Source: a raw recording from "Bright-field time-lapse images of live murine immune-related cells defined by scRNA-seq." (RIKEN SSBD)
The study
Single live mouse cells were filmed in bright field, then isolated by an automated cell picker and profiled by single-cell RNA sequencing, which gave each cell its type. One set covers three cell lines (T cell, leukemia, hematopoietic progenitor), the other primary blood mononuclear cells.

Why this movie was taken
It is one of many single-cell recordings that pair a cell's appearance over time with its sequenced type. This cell was assigned to the T cell line; the three lines were probably imaged as a mixture (inferred from the file name). No treatment, stimulus or control is recorded; medium, temperature and substrate are unknown. Greyscale transmitted light, Nikon Ti2-E inverted microscope, 20x objective, one focal plane, no fluorescent marker; brightness is optical contrast and depends on focus. 30 frames, 1 min apart, 0 to 29 min. The field is a 32 x 32 µm crop, enlarged 4x from 100 x 100 pixels (0.08 µm per pixel as shown), so fine detail is interpolated. The crop appears to be re-centred on the cell in each frame, so travel across the dish cannot be read. Contrast is fixed; no frames were dropped or averaged.

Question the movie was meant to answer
What do the outline, surface and visible interior of this cell look like over 29 min, and do they change?

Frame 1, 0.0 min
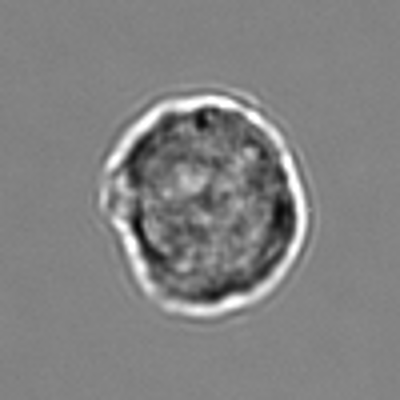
The system is a single living mouse T cell line cell. In lymphoid cells a large nucleus usually sits inside a thin shell of cytoplasm holding mitochondria, vesicles and lipid droplets, bounded by a membrane on an actomyosin cortex. Cortical tension rounds the cell up, while local actin polymerisation pushes out ruffles, and pressure can lift membrane off a weakened cortex as a bleb. No stimulus is recorded, so the recording asks how much outline, surface and interior change by themselves before the cell is picked and sequenced.

At the start the cell is intact and nearly round, about 16–17 µm across. That is far larger than a typical resting mouse T cell and fits a growing, cycling line. The continuous refractile edge argues against lysis. Its contour is slightly faceted, so the cortex is not uniformly taut, and one low, paler bulge a few micrometres wide protrudes from one flank. The bulge could be a bleb or a small actin-driven ruffle; its lifetime and shape changes should help separate them.

Inside, a broad mottled region partly bordered by dark arcs is probably the nucleus, with the arcs marking peripheral cytoplasm. The brighter central patch might be a nucleolus, and the compact dark spot near the margin a vesicle or droplet. Without a label, and in one focal plane, these identities remain guesses. No condensed chromosome plate or cleavage furrow is evident.

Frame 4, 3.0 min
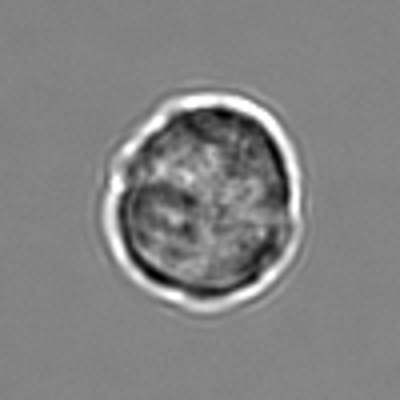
The cell keeps remodelling its surface without spreading or polarising, so its cortex is active while the cell body stays rounded. The flank bulge has flattened within the first minute. A small pointed protrusion then appears on another side and is gone a minute later, and by 3 min there is a shallow notch on the original flank and a low, thin-edged bump almost opposite. Local cortical weakening followed by actomyosin recovery would give this turnover, but so would brief actin ruffles. One-minute sampling is too coarse for lifetime alone to separate them, as I had hoped. Rolling of the cell could also carry protrusions out of view.

The overall size barely changes, which argues against swelling or shrinkage. The interior rearranges every minute: the dark marginal spot and central bright patch cannot be followed, weakening the nucleolus guess. A rounded, dark-bordered domain now lies against one flank, perhaps a nuclear lobe or cytoplasm brought into focus by rotation.

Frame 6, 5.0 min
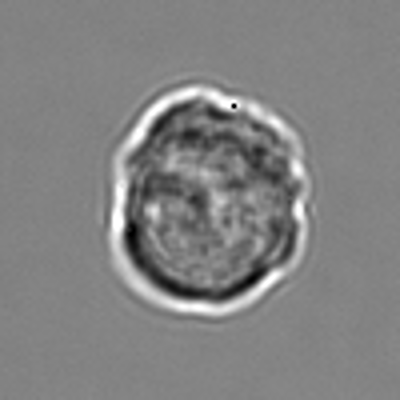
The cell briefly rounds up and then elongates slightly, as would happen if cortical tension became uneven and let cytoplasm shift toward one end. It is close to circular at 4 min, but by 5 min measures about 18 by 15–16 µm. An irregular cap has formed at one end, set off by shallow indentations on both flanks, while the opposite end stays smooth. This may be the start of front–rear polarity or just a broader cortical fluctuation; the indentations are too shallow to call a cleavage furrow.

The low bump seen at 3 min persists for at least two minutes and is broader by 5 min, so not every protrusion collapses within a minute. Its stable position beside the smooth end makes rapid rolling less likely here.

Granular material now forms a dark arc beneath the cap, and a fine curved border follows the smooth end, possibly the nuclear edge. The round pale patch at 4 min cannot be followed, so it does not rescue the nucleolus guess.

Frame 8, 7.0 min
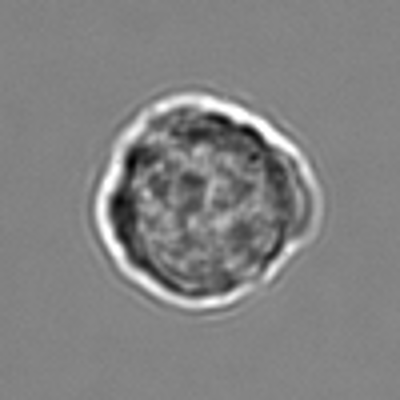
The cell abandons its brief elongation and pushes out a new surface bulge, so the 5 min shape was probably a passing cortical fluctuation, not the start of stable polarity. By 6 min it is close to round again, about 17 µm across with blunt corners, and one flank already bows outward over a fine inner line. By 7 min a smooth, pale lobe about 2 µm deep stands out on that flank, slightly away from the earlier low bump and possibly growing from it.

The lobe's thin outer edge, clear contents and line across its base fit a bleb, with fluid cytoplasm lifting membrane off the cortex faster than granules can enter. A thin actin ruffle remains possible; refilling with granules or retraction would help decide.

Inside, the dark band along the smooth end shifts toward the flank opposite the lobe, probably as peripheral cytoplasm redistributes around a large nucleus. A compact dark spot, perhaps a vesicle or droplet, keeps its place within about 0.6 µm from 6 to 7 min, where only a blurred dark patch lay at 5 min, which argues against rapid rolling. The curved border at the smooth end is clear again, supporting a nuclear edge.

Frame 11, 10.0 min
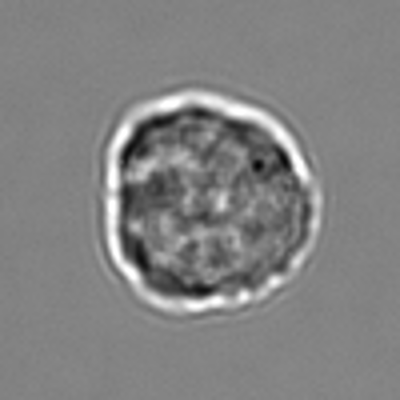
The cell repeats the bulge-and-recover cycle at a new site, so its cortex seems to yield locally without setting up a stable front. By 8 min the flank lobe has lost its basal line, and mottled material reaches a blunt corner where the lobe stood. This refilling and partial retraction favours a bleb over a thin ruffle. At 9 min a larger clear lobe, about 3 µm high and 6 µm wide, rises from a different side. The dark curve across its base continues the body outline, and could be the detached cortex or the nuclear edge. By 10 min the lobe is gone, probably as actomyosin reassembled beneath the membrane; in blebs generally expansion takes 10–30 s and retraction 1–2 min [PMC4632591], which fits this turnover.

The cell is then a rounded body, about 17 µm across, with one flattened side and fine beading along part of the margin, perhaps small membrane folds.

The compact spot is uncertain at 9 min but returns sharply near its former place, suggesting a droplet or vesicle moving through focus and again arguing against sustained rolling.

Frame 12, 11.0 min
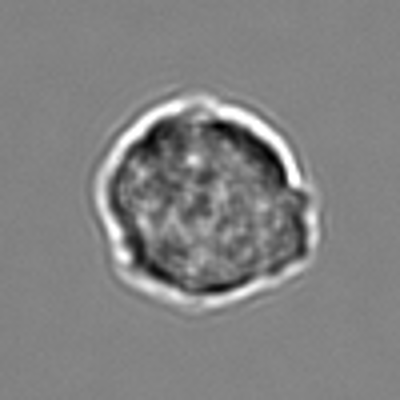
The cortex yields again, this time on the flank next to the beaded margin. Within a minute the cell pushes out a blunt shoulder about 6 µm wide and 1–2 µm high, with a sharp notch at one end. Unlike the clear lobe at 9 min, it already contains mottled material and has a dark inner edge. It may be a bleb that filled between frames, or cortex and cytoplasm bulging together as neighbouring cortex contracts. The beading has smoothed out, so membrane folds may have been drawn into the shoulder, though a focus change could also hide them.

Elsewhere the flattened side has bowed outward, and a small pale blister sits at another point on the edge. Overall width stays about 17–18 µm, which fits redistribution of contents better than swelling.

The compact dark spot is gone. A bright spot appears about 5 µm away, but one frame cannot show whether it is the same droplet at another focus. Its loss, with the reordered interior, weakens the earlier case against rolling.

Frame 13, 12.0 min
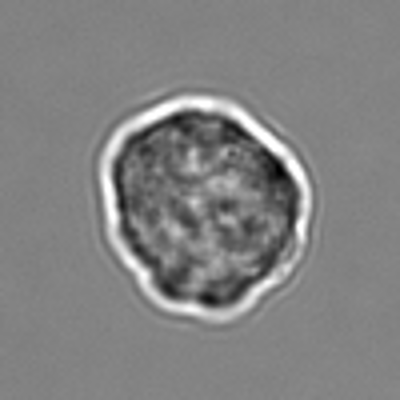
The cell takes back its shoulder within a minute and bulges on a neighbouring flank, so cortical yielding shifts around the surface without settling into a front. The sharp notch has smoothed out where the shoulder stood, and a thin, pale blister about 3 µm long remains near its former lower end. This may be membrane not yet pulled back onto the cortex, or a new small bleb.

Next to the blister, the cell extends a blunt lobe about 7 µm wide, set off by shallow indentations and already holding mottled material. Its breadth and granular contents suggest cortex and cytoplasm displaced together by uneven contraction rather than a fresh clear bleb, although one that filled between frames would look similar. It resembles the passing cap at 5 min. The cell is now about 18 by 17 µm, so its contents have shifted with little sign of swelling.

The small blister elsewhere on the edge has gone. A blurred bright patch stays near the previous bright spot; if it is the same droplet or vesicle, large rotation over this minute is less likely, but the rest of the interior cannot be matched.

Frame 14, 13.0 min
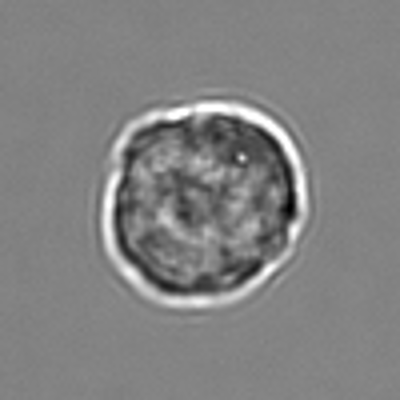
The cell pulls in its broad lobe and rounds up, so the elongation at 12 min was another passing cortical fluctuation. It is now nearly circular, about 16–17 µm across, and its former lobe end is smooth. Probably actomyosin tension evened out around the cortex; the slightly smaller outline may mean the cell became taller, not that it lost volume.

Recovery is incomplete beside the old lobe. The pale blister has become a low, thin-edged strip with a sharp notch at one end and grey material inside, as expected if cytoplasm is refilling a bleb. Two shallow new notches elsewhere suggest local cortical pull or membrane folding.

A brilliant, dark-ringed spot now lies within 1 µm of a small dark, pale-ringed spot at 12 min. This is a better match than the blurred patch I favoured then. The reversed contrast fits one droplet or vesicle crossing focus, arguing against large rotation, although the surrounding interior has rearranged.

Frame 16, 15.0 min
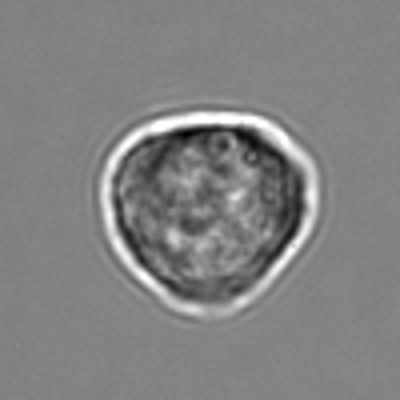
The cell clears one patch of surface irregularity, briefly puckers another, then flattens into a rounded triangle. By 14 min the thin strip and its notch have been smoothed into the contour, which fits a bleb finishing its retraction. Across the cell, the shallow notch from 13 min has become a flattened, crumpled flank with a bright fold and a thin, pale blister below it. Probably the cortex contracted there and buckled the membrane. That flank is smooth again at 15 min, when three straighter sides meet at blunt corners and the width reaches about 17.5 µm, as expected if cortical tension became uneven around the cell. No front persists.

The bright, dark-ringed spot stays within 1 µm of its place through 15 min, so it is probably one droplet or vesicle, and large rotation is unlikely. A larger dark, pale-ringed spot now lies beside it, perhaps a second vesicle coming into focus. A central dark patch is also roughly traceable, possibly chromatin or a nucleolus, so the interior is less completely reshuffled than I suggested.

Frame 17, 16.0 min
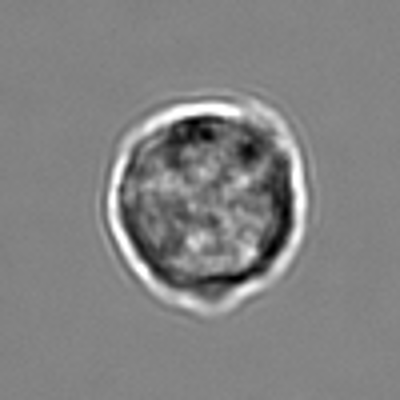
The cell squeezes in from its sides and appears to yield at two places, so tension is again redistributing around the cortex without setting up a front. The broad triangle has lost a side corner and narrowed from about 17.5 to 16 µm, while the opposite axis has lengthened slightly to about 17 µm, which fits shape change at near-constant volume.

At the former end corner, a small pointed protrusion remains, about 1.5 µm high, with uniform grey contents and a dark line across its base. This may be membrane separating from a contracting cortex, as in the clear lobe at 9 min, although its pointed tip would also fit a small ruffle. Near the paired spots, the sharp edge gives way to a faint, thin strip about 4 µm long, probably a shallow blister or fold.

Two dark spots probably match that pair: the bright one has reversed contrast within about 0.5 µm, while its neighbour has shifted about 1.5 µm. Focus changes and local cytoplasmic movement explain this better than large rotation.

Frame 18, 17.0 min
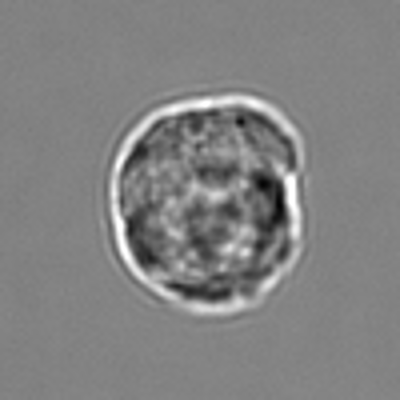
The cell now draws in one flank hard against the place where it yielded at 16 min. That flank moves inward by nearly 1 µm, probably by local cortical contraction, and leaves an abrupt step, 1–2 µm deep, at one end of a broad, smooth shoulder about 8 µm long beside the paired spots. The shoulder sits where the faint strip was, and its outer edge has moved out only about 0.3 µm since then, so membrane lifted by 16 min has mostly filled and smoothed rather than newly inflated. Its fairly even grey contents and the sharp step, where cortex still holds the membrane, suggest a bleb taking up cytoplasm pushed from next door. One-minute sampling cannot exclude a broad ruffle.

At the far end, the pointed protrusion has broadened into a rounded contour and the clear gap above its base has closed, which fits cytoplasm refilling detached membrane. Overall size changes little, so swelling is unlikely.

Two dark spots could be the earlier pair, one displaced about 2.5 µm and the fainter one about 1 µm in the same sense around the cell. Local flow or partial rotation would explain that, so my case against large rotation is weaker here.

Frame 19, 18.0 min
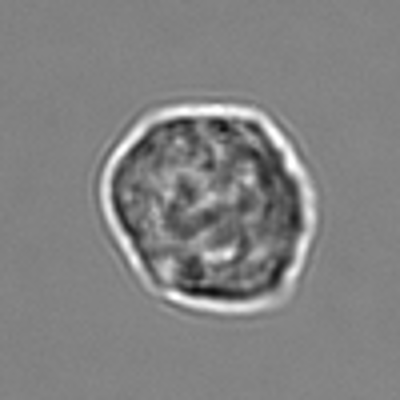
The cell reverses its pattern of cortical yielding on the flank where it bulged at 17 min. The broad shoulder has been drawn in to a nearly straight side, while the adjoining flank, flattened and apparently contracted a minute ago, now bows outward over about 8 µm. A shallow notch stays near the old step, perhaps where cortex still holds the membrane. This exchange fits actomyosin recovering beneath the shoulder as fluid moves next door. The notch and the one compact spot that can still be matched have both shifted about 12° in the same sense around the cell, so a small roll may have added to the change in profile. The shoulder's loss within one minute favours a bleb but does not exclude a ruffle.

The opposite flank has straightened between two blunt corners. The cell is wider, from about 15.5 to 17 µm, but shorter along the other axis, from about 17.5 to 16.5 µm, as expected if volume is roughly constant.

The matched spot lies about 1.5 µm from its last place, but its partner has no sharp match, so the partial rotation stays tentative. The interior shows no recognisable chromosome plate.

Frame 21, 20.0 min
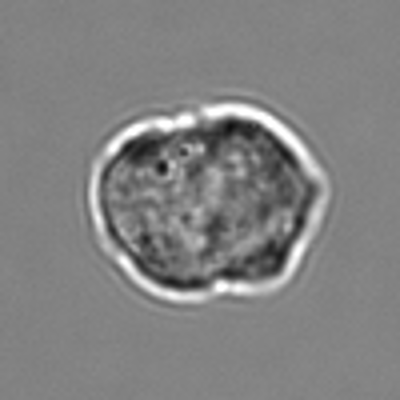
The cell stretches along one axis while probably turning part-way round, and reaches its most elongated shape so far, about 19 by 16 µm by 20 min, as would happen if cortical tension stayed uneven for more than a minute. Its area barely changes, so some flattening at near-constant volume would explain the length. Since 18 min the long axis has swung by roughly 50° and the outline pattern matches best after a turn of nearly 30°. The earlier spot pair, if the two sharp dark spots about 2 µm apart beside a beaded notch are the same, has moved about 35–45° in the same sense. Only faint ringed candidates link the pair through 19 min, but the agreement between surface and interior now favours partial rotation of the cell over separate local flows.

At 19 min a pale strip at one flank lies outside a fine dark curve, perhaps the cortex under a shallow bleb or the nuclear edge. The strip is gone by 20 min, which would fit refilling. The cell then has notches on opposite flanks, one of them beaded, leaving a waist of about 14 µm, and a small pointed corner at one end. The notches probably mark local contraction or folding; they are too shallow, and seen too briefly, to call a cleavage furrow, and no separated chromosome masses are evident.

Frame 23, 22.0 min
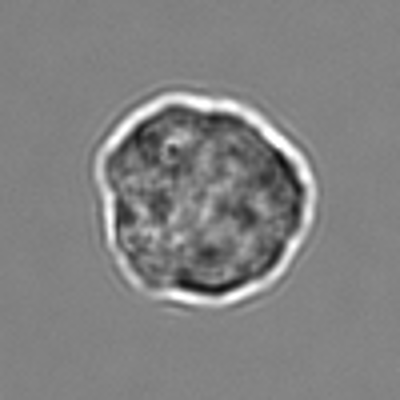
The cell relaxes its long-axis stretch and returns to a rounded, many-cornered body, so the uneven cortical tension behind its longest shape lasted only a few minutes. It first smooths itself: by 21 min both flank notches and the beading have gone and the pointed end has blunted, leaving only a small notch beside it. Loss of the paired notches so quickly argues further against a cleavage furrow and fits passing cortical contraction or membrane folding. The cell is then still about 18 by 15.5 µm; it widens mostly in the next minute, reaching roughly 17.5 by 17 µm, probably as cytoplasm shifts sideways.

By 22 min the end that had stayed smooth carries a blunt corner above a shallow notch, so the cortex is now deforming there too.

The larger dark spot stays within about 0.5 µm to 21 min, making large rotation unlikely over that minute. The pale-ringed spot at 22 min, nearly 2 µm away, could be the same vesicle or droplet, or its former neighbour back in focus.

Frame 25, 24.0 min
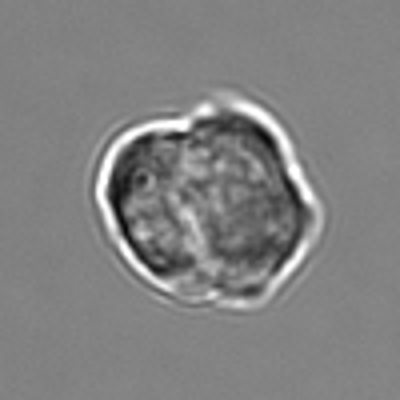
The cell stays rounded to 23 min, then contracts unevenly, pulling in its margin at two nearly opposite sites while bulging between them. By 24 min it has a sharp step on one flank, topped by a pale, thin-edged blister, and a smaller notch across from it. A pale corner also protrudes on the larger side, perhaps another small bleb. Overall width reaches about 18 by 17 µm, as expected if cytoplasm was displaced by local cortical pull.

A pale band runs part-way between the notches, separating a smaller domain from a larger rounded one. This could be a nuclear edge, a cleft between nuclear lobes or a membrane fold. With unequal sides and no visible separated chromosome masses, it is not evidence of division; persistence and deepening would be needed.

The dark spot regains a bright neighbour at 23 min, about 1.5 µm away, supporting two vesicles or droplets at different focus. By 24 min the likely same dark spot lies about 2.5 µm away and nearer the margin; its neighbour is lost. The spot, the blunt corner outside it and the dip beside that corner have all moved about 25° in the same sense since 23 min, which favours partial rotation of the cell over cytoplasmic flow alone, with the dip deepening into the step as it moves.

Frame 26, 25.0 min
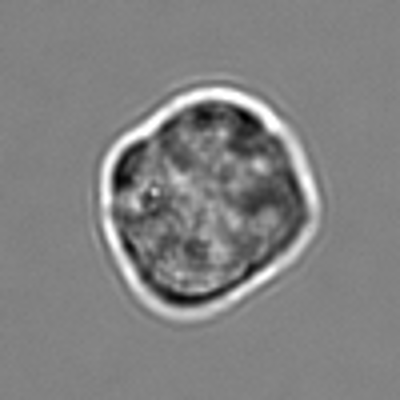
The cell releases the pinch it made at 24 min: its cortex smooths on both sides and the pale band between the two domains disappears within the minute. The sharp step and its blister give way to a shallow dip about 3–4 µm further round the margin, and the opposite notch is now a smooth, convex end. The band therefore failed the persistence test for a division cleft, and was more likely a passing fold or a nuclear edge that left focus.

The cell lengthens to about 18.5 µm across the former pinch and narrows slightly, to about 17.5 µm, as expected if cytoplasm flowed back where cortical tension eased. The pale corner opposite the droplets remains as a blunt, greyer angle, which fits a small bleb refilling.

A bright spot beside a dark patch lies about 1.5 µm from the earlier dark spot, probably the same vesicle or its neighbour at another focus. It and the dip shifted in the same sense, but the blunt corner stayed put, so local flow and cortical remodelling fit better than whole-cell rolling.

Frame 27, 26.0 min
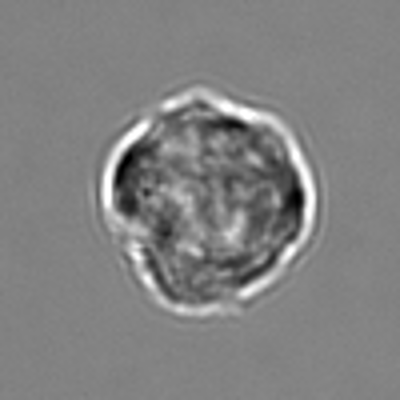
The cell's cortex now pulls in at several places at once, puckering a margin that was smooth a minute ago. Beside the droplets it has drawn in a sharp notch with a pale, faint edge, and two smaller steps interrupt the outline elsewhere. Local actomyosin contraction buckling slack membrane would explain these. The gaps in the bright edge probably mark folds tilted out of focus, since preserved size and interior contrast argue against rupture.

The formerly smooth, domed end now rises to a low point about 1 µm high, with grey contents above a dark inner border. It could be a small bleb or a ruffle tip. The blunt corner has rounded off, as expected if its cortex recovered, but the shallow dip has not filled: it survives near its old place as one of the small steps, so cortex there is probably still pulling. The cell remains about 18 by 17 µm, so swelling is unlikely.

A compact dark spot lies within 1 µm of the earlier bright one, probably the same droplet or vesicle crossing focus, which again argues against large rotation.

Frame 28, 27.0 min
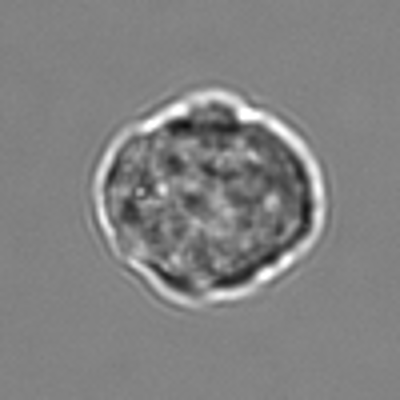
The cell rounds out the low point at its domed end into a blunt lobe while its puckered flank relaxes, so the same patch of cortex stays weak for a second minute. The lobe is about 5 µm wide and no taller than the point it replaces, so it has broadened and filled more than it has risen. It has smooth grey contents, abrupt shoulders where cortex probably still holds the membrane, and a dark band across its base. The rounded tip and shoulders fit a bleb better than the ruffle tip I allowed at 26 min, although retraction would be a stronger test.

Beside the droplets, the sharp notch has opened into a shallow dip and the flank bows outward. The edge is nearly continuous again, supporting folds rather than rupture. The cell's longer axis has switched, from about 17 by 18.5 µm to 18.5 by 17.5 µm, as expected if cytoplasm moved sideways without swelling.

A bright, dark-ringed spot lies about 0.6 µm from the earlier dark one, with a bright neighbour about 1.8 µm away. Their return near the 23 min spacing supports two droplets or vesicles crossing focus, and makes large rotation unlikely.

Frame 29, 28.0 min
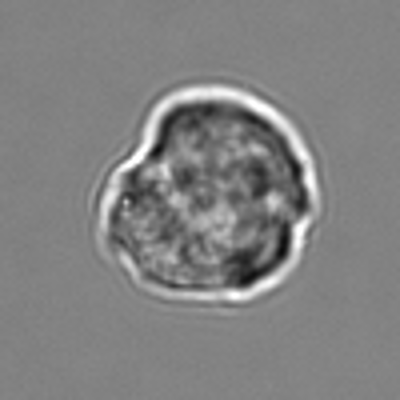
The cell draws in its margin at two nearly opposite sites and bulges broadly between them, a larger version of the uneven contraction at 24 min. The small lobe no longer stands alone. Its shoulders and basal dark band are gone, and it has merged into a mottled dome about 14 µm across, bounded by a deep indentation on the droplet side and a sharp step opposite. The lobe filled rather than simply retracting, so the bleb reading stays likely but untested. Probably cortex pulled in at both sites and pushed cytoplasm into the dome, since overall size stays near 18 by 17.5 µm.

The neck is still about 13 µm wide, with no band across it or separated chromosome masses, so this is not evidence of division.

A bright patch near the step stays within 0.5 µm, while the likely droplet, now fainter, lies about 1.5 µm closer to the margin. Its neighbour cannot be matched with confidence. Local cytoplasmic displacement explains this better than whole-cell rolling.

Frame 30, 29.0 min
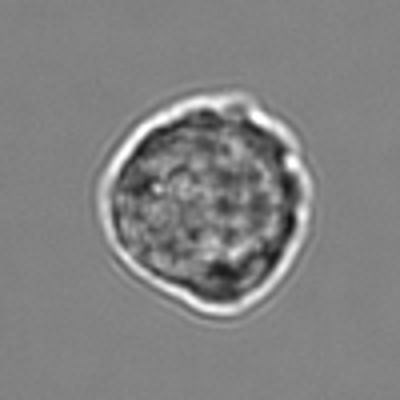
The cell lets go of its broad two-sided pinch and rounds up, so its cortex once again recovers rather than cleaving or fixing a front. The deep indentation on the droplet side becomes a smooth, convex flank, and the dome sinks into the body. Broadening, filling and now regression are compatible with a bleb origin for the lobe seen at 27 min, as actomyosin recovers beneath the membrane, although the lobe was never seen to retract by itself. The old dome margin is beaded and notched, with a pale blister about 2.5 µm wide, probably slack membrane folding. The opposite end swells into a blunt corner as the cell becomes about 17.5 by 16.5 µm, with no sign of swelling or lysis.

A bright spot about 2.5 µm inward may be the droplet returning, although a nearer bright patch could also match. It and a dark patch at the blunt end shift in the same sense around the cell, so partial rotation is possible.

Over 29 min, outline and interior change continually, but the cell stays intact and undivided.

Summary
The cell behaves like a pressurised body held by a contractile actomyosin cortex: where the cortex yields, cytoplasm pushes the membrane out, and recovery draws it back. This mechanism is inferred from shape, as nothing is labelled. The cell starts nearly round, with one low, pale bulge (0 min). Its flank then bulges and recovers (6–8 min), a clear lobe comes and goes (9–10 min), and a notched shoulder forms at 11 min and is lost by 12 min. At 17 min one flank contracts beside a broad shoulder, and the pattern reverses at 18 min. The cell stretches to about 19 by 16 µm by 20 min, probably turning as it does so, then relaxes by 22 min. Its margin is notched from nearly opposite sides at 20, 24 and 28 min, each time smoothing within a minute. A lobe at 26–27 min merges into a dome that sinks by 29 min. No front or division follows, and the projected area stays within about 7% of its mean.

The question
The movie answers this partly. The outline is clear: a rounded cell, usually 16–18 µm across, that changes shape from minute to minute but returns to near-round (4, 13, 29 min). The surface carries transient bulges, notches, blisters and beading (11, 17, 24, 29 min), so it changes too. The interior is mottled, with dark peripheral arcs and small compact spots, and its pattern shifts in most frames. Part of that shift is probably rotation, since spots and outline turn together from 18 to 20 min and from 23 to 24 min; how much of the rest is focus or flow stays unresolved, as does what the structures are. Bleb versus ruffle is only favoured: known blebs expand in 10–30 s and retract in 1–2 min [PMC4632591], too fast for one-minute sampling. One cell cannot show what is typical of T cells.

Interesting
1. The cell bulges repeatedly at different sites without setting up a front. This could be bleb-like cortical instability in a poorly adherent cell, or stress or early apoptosis, although no shrinkage or fragmentation is seen. Confidence is high for the turnover, moderate for blebs. Image membrane and F-actin every few seconds, inhibit myosin II with blebbistatin, and add annexin V. Arp2/3 loss should remove ruffles but not blebs, since Arp3-depleted mouse T cells lose lamellipodia and bleb more [PMC7028084].

2. The cell is notched from nearly opposite sides at 20, 24 and 28 min. Cortical tension may oscillate, or the spacing may be chance. Another cell of the same line also pinches from two sides (23 min) and recovers, so the pinch need not be peculiar to this cell. Confidence is low for a rhythm, with three events. Film longer with a myosin reporter and test for periodicity; a DNA dye would show whether the pale band at 24 min is a nuclear cleft.

3. One or two compact spots, switching contrast, keep their place for minutes (6–8, 13–16, 25–27 min) but end about a quarter turn further round the cell, mostly between 16 and 25 min. If they are the same pair, the cell turns in bouts. Confidence is moderate for persistence within each spell, lower for one pair throughout, and low for identity; they may be lipid droplets or vesicles. Test with BODIPY and LysoTracker in z-stacks, with a surface bead to report rolling.

